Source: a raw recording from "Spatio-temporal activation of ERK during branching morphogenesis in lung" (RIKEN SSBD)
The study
The dataset images ERK activity in embryonic mouse lungs expressing the cytoplasmic FRET biosensor hyBRET-ERK-NES, either as an intact lobe or as mesenchyme-free epithelium in Matrigel with FGF1, FGF7 or a MEK inhibitor.

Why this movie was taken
It is the inhibitor recording. Isolated lung epithelium (E12.5 and Matrigel inferred from the paper; growth factor not recorded) is filmed before and after 1 µM PD0325901, which inhibits MEK, the kinase directly upstream of ERK. Left: YFP (FRET) emission, grey; nuclei are unlabelled. Right: YFP/CFP ratio of the same field, blue (1.07, low ERK activity) through green to red (1.68, high), brightness following fluorescence; saturated pixels are grey. The apical side of the epithelium faces the lumen. Two-photon, plane 4 of 6, 0.707 µm/pixel, 43 frames about 7.3 min apart, 0 to 304 min. Two consecutive series of one specimen are joined: frames 1-13 (0-87 min) are before the drug, frames 14-43 (from 93 min) after. Frames 11 and 32 are black (files unavailable). Ratio is smoothed; colour in dim areas or debris is unreliable; frames are not registered; ratios cannot be compared with other movies.

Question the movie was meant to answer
How do the level and spatial pattern of the ERK biosensor ratio, and the shape of the epithelium, compare before and after MEK inhibitor addition?

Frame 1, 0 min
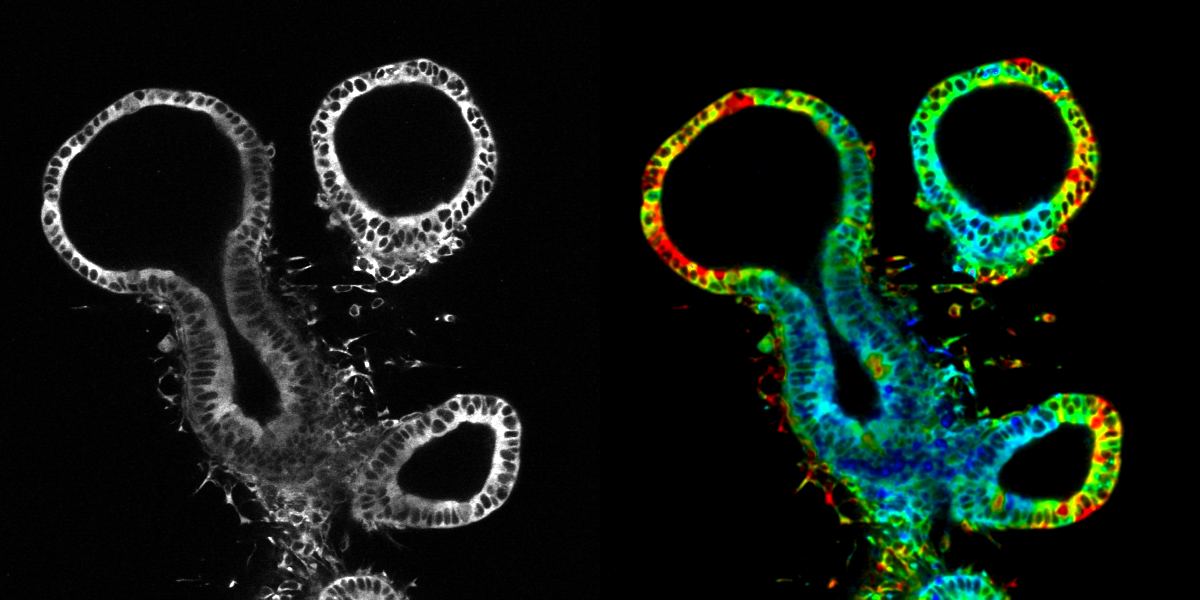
This is the epithelium of an embryonic lung, a single sheet folded into tubes and buds. Apical surfaces enclose fluid-filled lumens, while the basal side faces the matrix and, normally, the mesenchyme. In the lung, mesenchymal FGF activates epithelial FGFR2, and Ras, Raf, MEK and ERK relay that signal to growth and cell shape; here the mesenchyme was removed, so ligand probably comes mainly from the medium. PD0325901 will block MEK, testing how far the biosensor's ratio pattern and the tissue's form depend on continuing MEK-to-ERK signalling. The sensor is kept out of nuclei, which therefore appear as dark holes.

Before the drug, ERK activity is patterned along the epithelium. It is highest in the thin, low cells of the swollen distal bud wall and at the rounded end of the smaller bud, and lowest in the tall, crowded columnar cells of the stalk and the junction between branches. The separate ring, probably another bud cut across, is high only along the wall facing away from the stalk. Its wall facing the large bud is equally thin (about 21 µm) yet as low as its thick side, so thinness alone does not set the level. Neighbouring cells differ, and a few high-ratio cells sit within the quiet stalk. Ligand access, tip identity, or stretch and curvature could contribute; in E12.5 explants grown in FGF10, ERK activity correlates with tissue curvature (PMC11364422). The loose cells outside the epithelium are probably residual mesenchyme.

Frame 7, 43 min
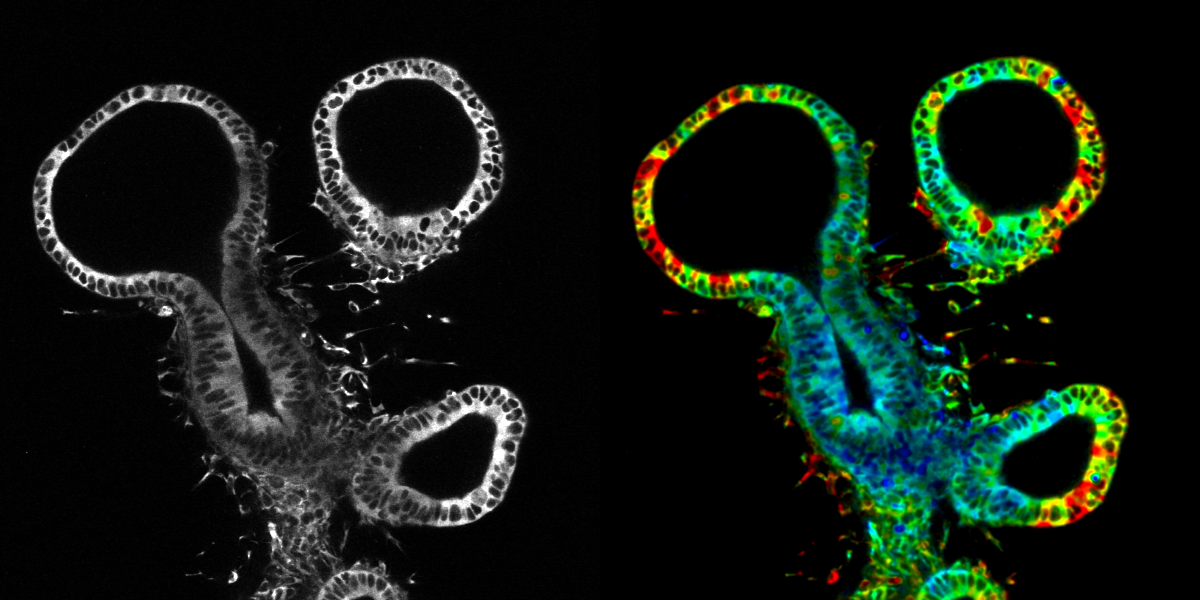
Before the drug, the epithelium holds a stable regional ERK pattern, built from cells whose individual activity fluctuates. The distal bud wall and small bud tip stay high and the stalk low, while the highest-ratio patches shift along the distal walls between frames. Something tissue-wide, such as ligand access, cell identity or wall tension, probably sets the average, with cell-level pulses on top.

The isolated high-ratio cells in the stalk are transient: one beside the lumen is gone by 14 min, and others appear elsewhere. Similar cells arise in the ring's thick side from about 29 min, some near the lumen and without a clear nuclear hole. This suggests mitosis, when nuclei move apically and the envelope breaks down. Related ERK sensors can also be phosphorylated by Cdk1, so these may not report ERK.

The stalk lumen narrows gradually while the buds stay inflated, through changing wall shape or a slightly shifted optical section.

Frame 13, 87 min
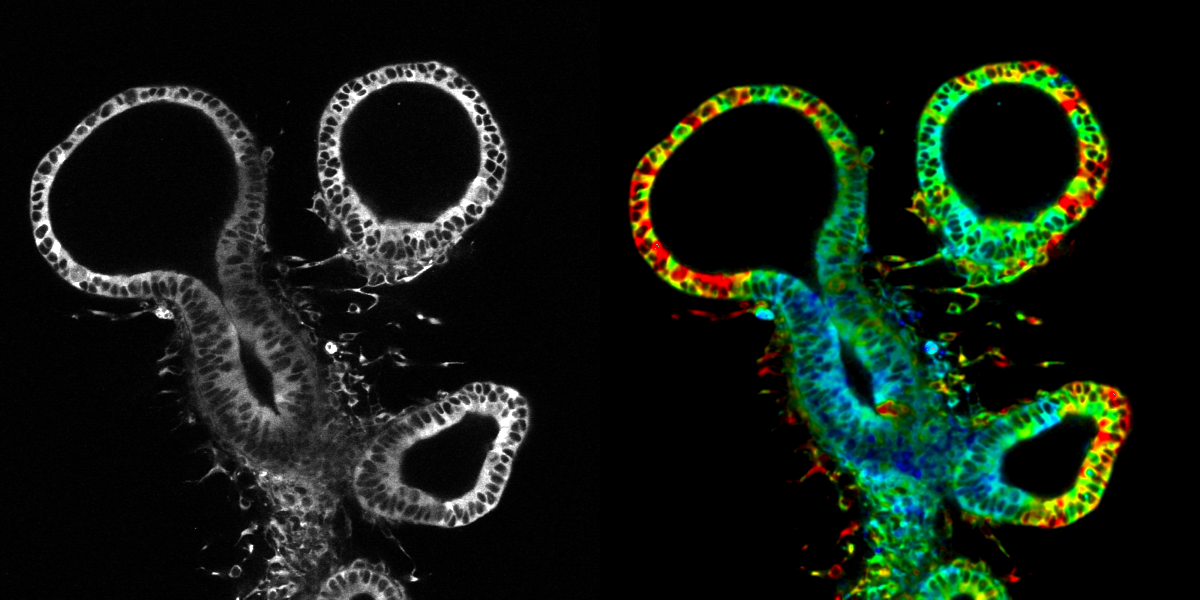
Just before the drug, the epithelium still holds its regional ERK pattern, so this is the baseline for MEK inhibition. The distal bud wall, small bud tip and the ring wall facing away from the stalk stay high, the stalk and junction stay low apart from a slight upward creep in the stalk, and the buds keep their shape.

On top of that pattern, the ring's thick side produces a multicellular pulse lasting roughly half an hour. A high-ratio cell sits near the lumen at 36-43 min, its neighbours are raised at 51 min, a compact cluster peaks at 58 min, and it is only partly down at 65 min before reaching background by 80 min. The clustered cells keep clear nuclear holes, so mitosis does not explain this event, which is better read as a shared ERK burst. In mouse skin, EGFR ligands released by one cell trigger such bursts in neighbours (PMC4337632), and that may happen here, though no source is visible. The high-ratio cell at the base of the stalk lumen at 80-87 min could still be an apical mitosis.

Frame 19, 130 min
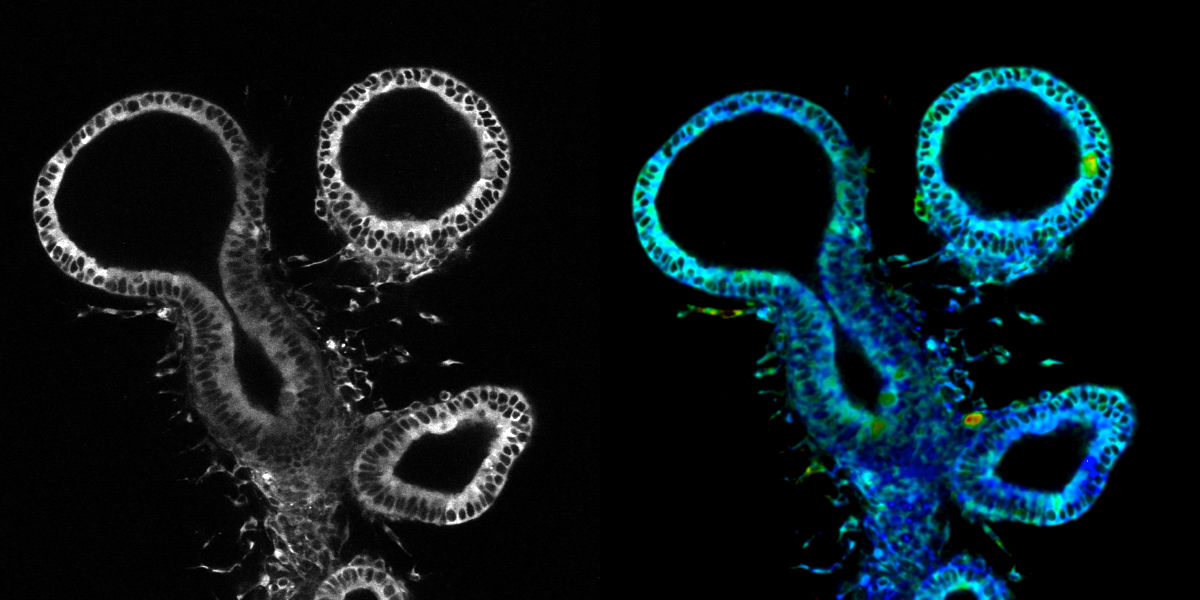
PD0325901 collapses ERK activity across the whole epithelium within about 15-20 min, so the earlier regional pattern depended on continuing MEK input. At 94 min the drug has probably only just arrived, as the distal bud walls remain high. By 101 min they have made about 60% of their fall, and by 109-116 min they are near a uniform low. With MEK blocked, phosphatases probably strip phosphate from ERK and the sensor. The stalk falls less because it began low. The loose outer cells drop too, but start to rise again at 130 min.

Scattered rounded cells without a clear nuclear hole still rise to a high ratio, including three along the bud's lower wall at 109 min and one in the ring that peaks at 123 min, and fade within one to three frames. Their escape from MEK inhibition supports mitosis with Cdk1 acting on the sensor; Cdk1 drives MEK-independent signal in related ERK reporters (PMC7615346). The dimmer background also makes them easier to see.

Form starts to change as well. The large bud's lumen, which had grown slightly before the drug, is about a tenth smaller in section by 130 min and its wall slightly thicker, while the narrowed stalk lumen reopens several-fold. A shifted section could contribute to both.

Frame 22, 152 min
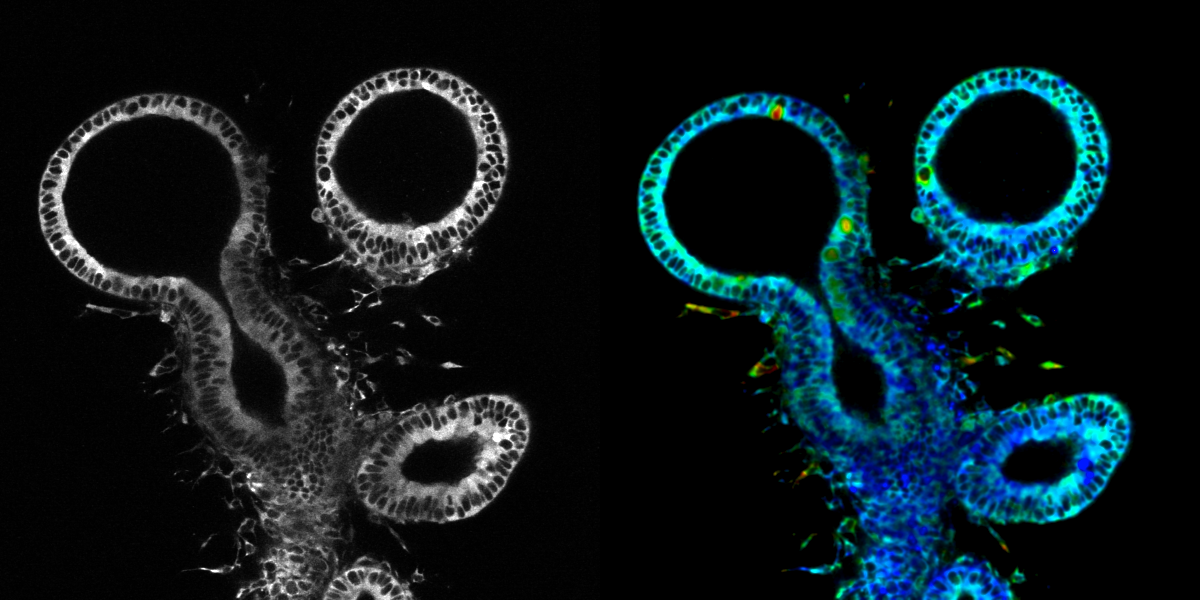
MEK inhibition keeps ERK activity low across the epithelium, with almost no recovery of the distal pattern about an hour after drug addition. The brief high-ratio cells that remain look increasingly like mitoses. On the outer surface of the ring, one cell, perhaps residual mesenchyme, shows a nuclear hole at 130 min, becomes rounded, hole-free and high at 138-145 min, and by 152 min is a smaller, low-ratio cell with a hole again. Nuclear envelope breakdown and reformation would explain that sequence, and Cdk1 the signal. No daughter pair is resolved, and neighbours do not follow.

The loose spindle-shaped cells continue the upward drift that began at 130 min while the epithelium stays low. Relief of ERK's negative feedback could be restoring some signalling there, but stress or unreliable ratios in thin cells could also explain it.

The small bud's lumen halves in section, mostly between 138 and 145 min, and its wall looks much thicker, with little change in the bud's outer outline. The large bud's wall also thickens, from about 16-17 µm before the drug to 19-20 µm. Over the same frames the cells at the stalk base come to be cut face-on as a cobblestone, so a shifted section probably explains part of this; taller cells and fluid loss remain possible.

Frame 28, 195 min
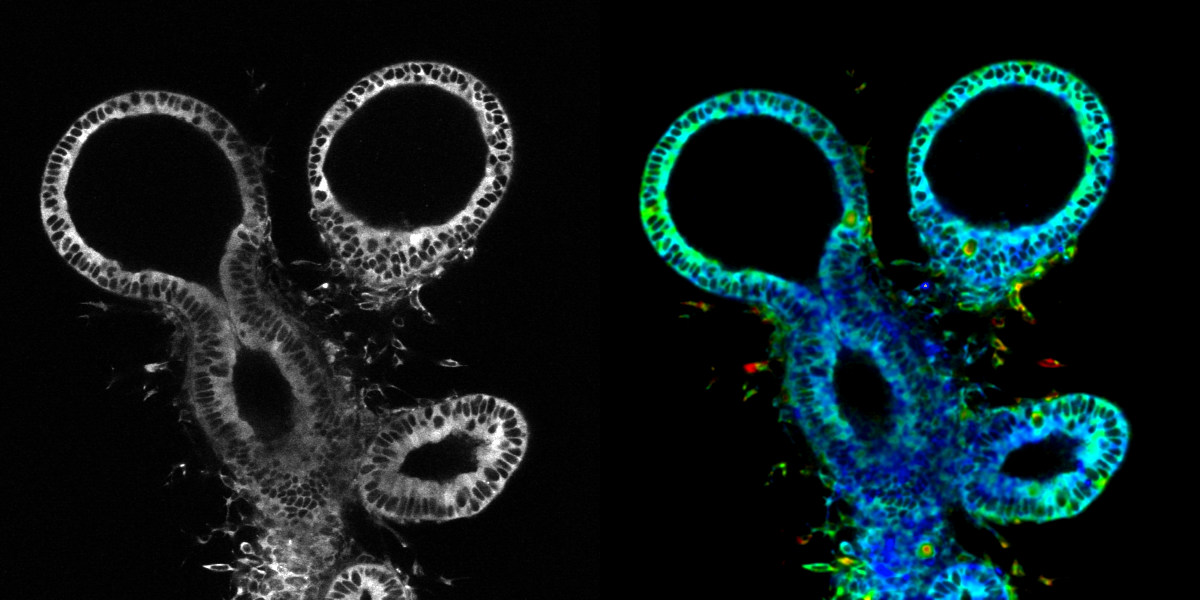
ERK-sensor signal now creeps back in part of the MEK-inhibited epithelium. By about 174 min the large bud's distal wall and the small bud's rounded end are modestly raised, and the ring's thin wall follows, while the stalk and the ring's thick side stay low. A distal bias thus faintly reappears, with the bud walls regaining only about a sixth of what they lost. In the ring it is not the old pattern, because the two opposite thin walls are now about equal. Lost negative feedback may be strengthening Raf input to incompletely blocked MEK, as MEK-inhibited tumour cells reactivate the pathway (PMC5628883), but drug loss is possible; uniform sensor drift alone would not favour distal walls. The loose outer cells climb further, some groups back to their pre-drug ratio, so they may escape inhibition sooner, with the same caution about thin cells.

A cell in the ring's wall strengthens the mitosis reading: its cytoplasm brightens in ratio around an intact, rounded nucleus at 152 min, the hole vanishes at 159-166 min as the ratio peaks, and the signal is gone by 174 min. This fits Cdk1 rising before envelope breakdown.

The lumens now change in different directions. The ring's grows by about a quarter in section from 152 to 195 min, the large bud's barely changes, and its neck appears closed off from the stalk lumen by 195 min. Fluid redistribution or a shifted, tilted section could explain this.

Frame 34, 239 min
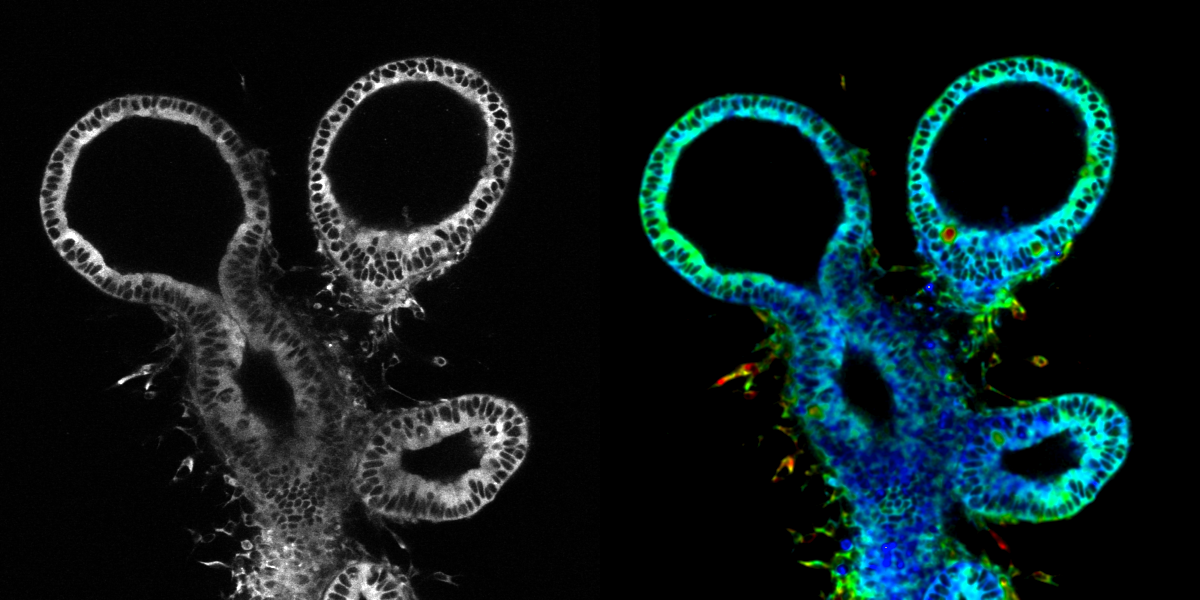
MEK-inhibited epithelium settles into a partial, patterned state rather than continuing to recover. The large bud's distal wall, the small bud's end and the ring's thin wall keep a modestly raised ratio, the stalk stays low, and no part of the epithelium regains its pre-drug level. Many loose outer cells, by contrast, are back near theirs. Feedback relief and incomplete inhibition might now be in balance, though some sensor drift remains possible.

Cells apparently still enter mitosis about two hours after the drug. Four cells in the large bud's wall flash between 203 and 217 min and have faded by 232 min; the clearest shows a raised rim around an intact nucleus at 203 min, then loses its hole and stays high at 210-217 min. The cell in the ring's thick side peaks at 203 min and is nearly down by 210, an apical cell in its thin wall flashes at 232 min only, and several stalk cells near the lumen rise at 210-217 min. Neighbours mostly do not follow, so Cdk1 remains likelier than spreading ERK activity.

By 232-239 min the large bud's apical outline is more angular, with groups of cells bulging inward. Slight lumen deflation or uneven apical tension could cause this. One isolated outer cell changes from spindle-shaped to rounded as its ratio falls, but keeps a nuclear hole, which argues against mitosis.

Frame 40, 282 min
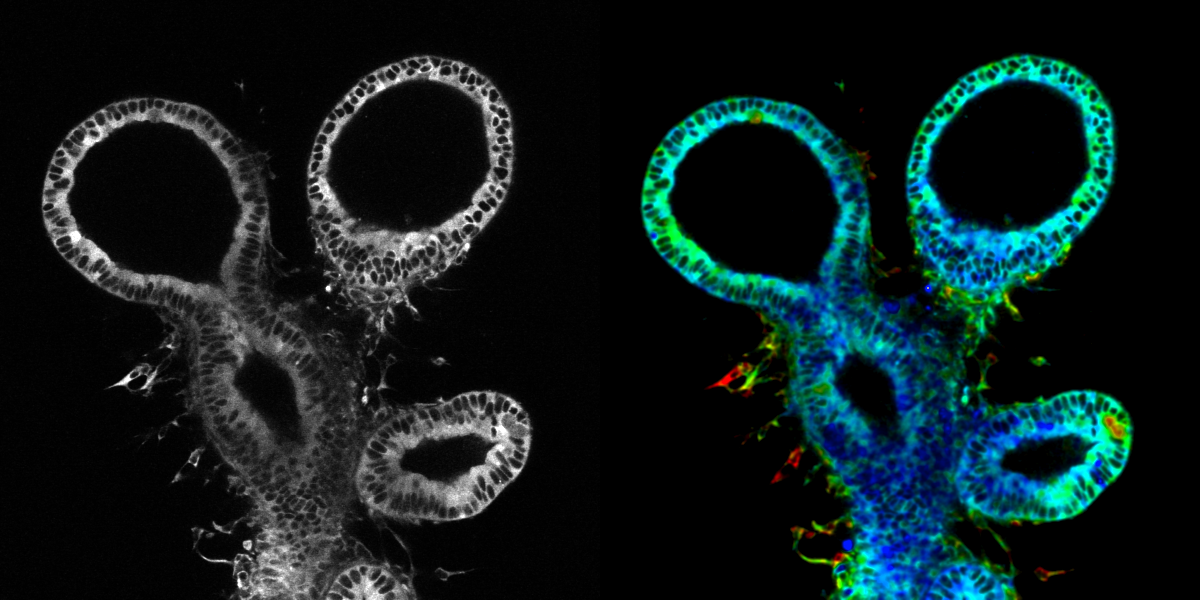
The MEK-inhibited epithelium holds its partial, patterned state three hours after the drug. The small bud's rounded end continues its slow rise and now matches the large bud's distal wall, while the stalk stays low. The cue that favours distal cells therefore probably persists, with some signal leaking past MEK, although drift is not excluded.

Mitosis-like flashes continue and mostly stay confined to single cells. The ring's apical cell is high at 239-246 min, shrinks at 253 and is gone by 261; a cell in the large bud's lower wall peaks at 246-253 min, rounded against the lumen, and vanishes as quickly. At the small bud's tip, two adjoining cells have enlarged nuclei and slightly raised cytoplasm at 275 min, and a two-lobed, hole-free high-ratio patch occupies that place at 282 min. Two neighbours entering mitosis together would fit.

The large bud's apical outline becomes rounder after about 253 min, but its lumen goes on shrinking, to roughly a fifth below its pre-drug section by 282 min, while its wall has thickened from about 16-17 to 21-23 µm. The ring's lumen, by contrast, is about a quarter larger than before the drug. Buds and tubes therefore persist without strong ERK activity over these hours, but their dimensions do not stay constant. Taller cells, fluid movement and a shifted section remain possible causes.

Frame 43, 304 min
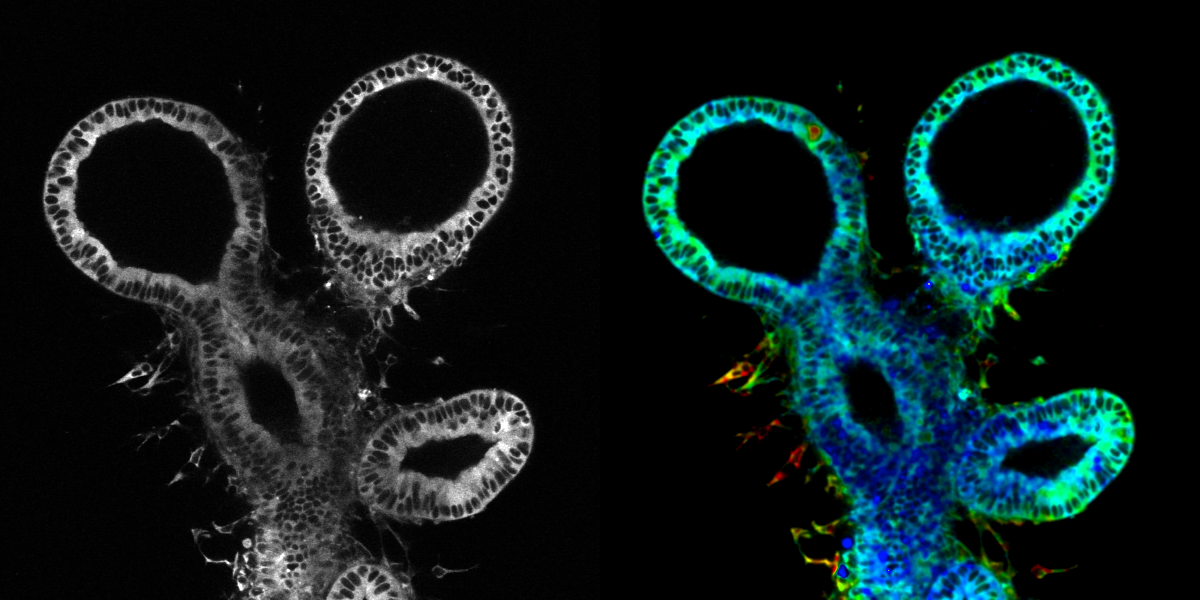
The MEK-inhibited epithelium ends in the same partial state, about three and a half hours after the drug. The large bud's distal wall, the ring's thin wall and the small bud's end remain modestly raised over a low stalk. MEK input therefore supplies most of the pre-drug ERK signal, while the weak distal bias probably reflects leak past the drug or feedback relief, with some drift still possible.

At the small bud's tip, the two high-ratio bodies are plainest at 290 min; only the lower one remains raised at 297, and both are gone by 304. Because two adjoining nuclei were visible there beforehand, two neighbouring mitoses are likelier than one cell dividing, and no wave spreads from them. The stalk cell beside the lumen fades similarly by 297 min. In the large bud's upper wall, a cell has a raised rim around an intact nucleus at 297 min, then is rounded, hole-free and high at 304 min, repeating the sequence expected at mitotic entry, but the movie ends before its outcome.

No new branch appears, and the lumens remain open. The large bud's lumen is about a quarter smaller in section than before the drug and its wall has thickened to 22-25 µm, with elongated cells packed side by side; the small bud's lumen is about a third of its former section, whereas the ring's is about a quarter larger. Without an untreated recording of equal length, these changes cannot be attributed to ERK loss.

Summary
Lung epithelium is a folded sheet whose apical side faces fluid-filled lumens. FGF receptors and Ras-Raf-MEK normally feed ERK, balanced by phosphatases. From 0 to 87 min the thin-walled distal bud, small bud tip and the ring wall facing away from the stalk held a high ERK-sensor ratio, while the columnar stalk, the ring's thick side and its opposite thin wall stayed low. Individual cells fluctuated on this stable pattern, and the ring's thick side fired one cluster pulse (36-65 min, peak 58). After PD0325901, the distal walls made about 60% of their fall by 101 min and were near-uniformly low by 109-116 min. By about 174 min a weak distal bias returned in both buds and the ring's thin wall, and persisted to 304 min well below baseline. Leak past the drug or lost feedback could explain it, with some sensor drift possible. Loose outer cells rose from 130 min, many to near their pre-drug ratio. Rounded cells flashed throughout, mostly singly and probably in mitosis. No new branch formed, but the large bud's wall thickened and its lumen shrank by about a quarter, the small bud's lumen narrowed, and the ring's lumen grew.

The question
For ERK, the movie answers clearly within this specimen: MEK inhibition removes most of the sensor signal and flattens its distal-high, stalk-low pattern. Compare 0 and 87 min with 109-116 and 152 min; 239 and 304 min show the partial, patterned return. The fall is too fast and too regional to be drift alone, but there is no vehicle control, and the final level may include drift.

For shape, the answer is partial. Tubes and buds persist, while the large bud's wall thickens from about 16-17 µm at 87 min to 22-25 µm at 304 min, its lumen shrinking from soon after drug addition. The small bud's lumen is narrower from 145-152 min, the stalk lumen reopens after narrowing before the drug, and the ring's lumen enlarges. Lumens changing in opposite directions do not suggest one uniform effect. One plane, a stalk base that becomes cut face-on from about 145 min, and no untreated recording leave the cause open.

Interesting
1. Single rounded cells reach a high ratio despite MEK inhibition. Several first brighten around an intact nucleus and then lose the hole (ring wall, 152-166 min; large bud, 203-217 and 297-304 min), and one on the ring's outer surface regains it (130-152 min). This probably reports mitotic Cdk1 acting on the sensor, as known for other ERK reporters (PMC7615346), so such cells could be miscounted as ERK pulses. Confidence is fairly high. Test with a histone marker, a phospho-dead sensor and a CDK1 inhibitor.

2. Distal walls regain a weak ratio bias under the drug, and the loose outer cells climb much further, many to near their pre-drug ratio. The distal cue may persist while feedback relief drives signal past MEK. Confidence is moderate for the bias and low for the cause and the outer cells. Test with phospho-ERK staining over time, a higher or renewed dose, and a phospho-dead sensor.

3. The large bud's thin distal cells appear to become taller after MEK loss, while the ring's thin wall does not. ERK may help keep distal cells flat, or lumen pressure may have dropped. In human lung tip organoids the same inhibitor instead shortens cells over days (PMC10281517), so an effect of ERK on cell height is not established here. Confidence is high for the thickening in this section and low for the cause. Test with 3D volumes, vehicle controls and pressure-controlled lumens.

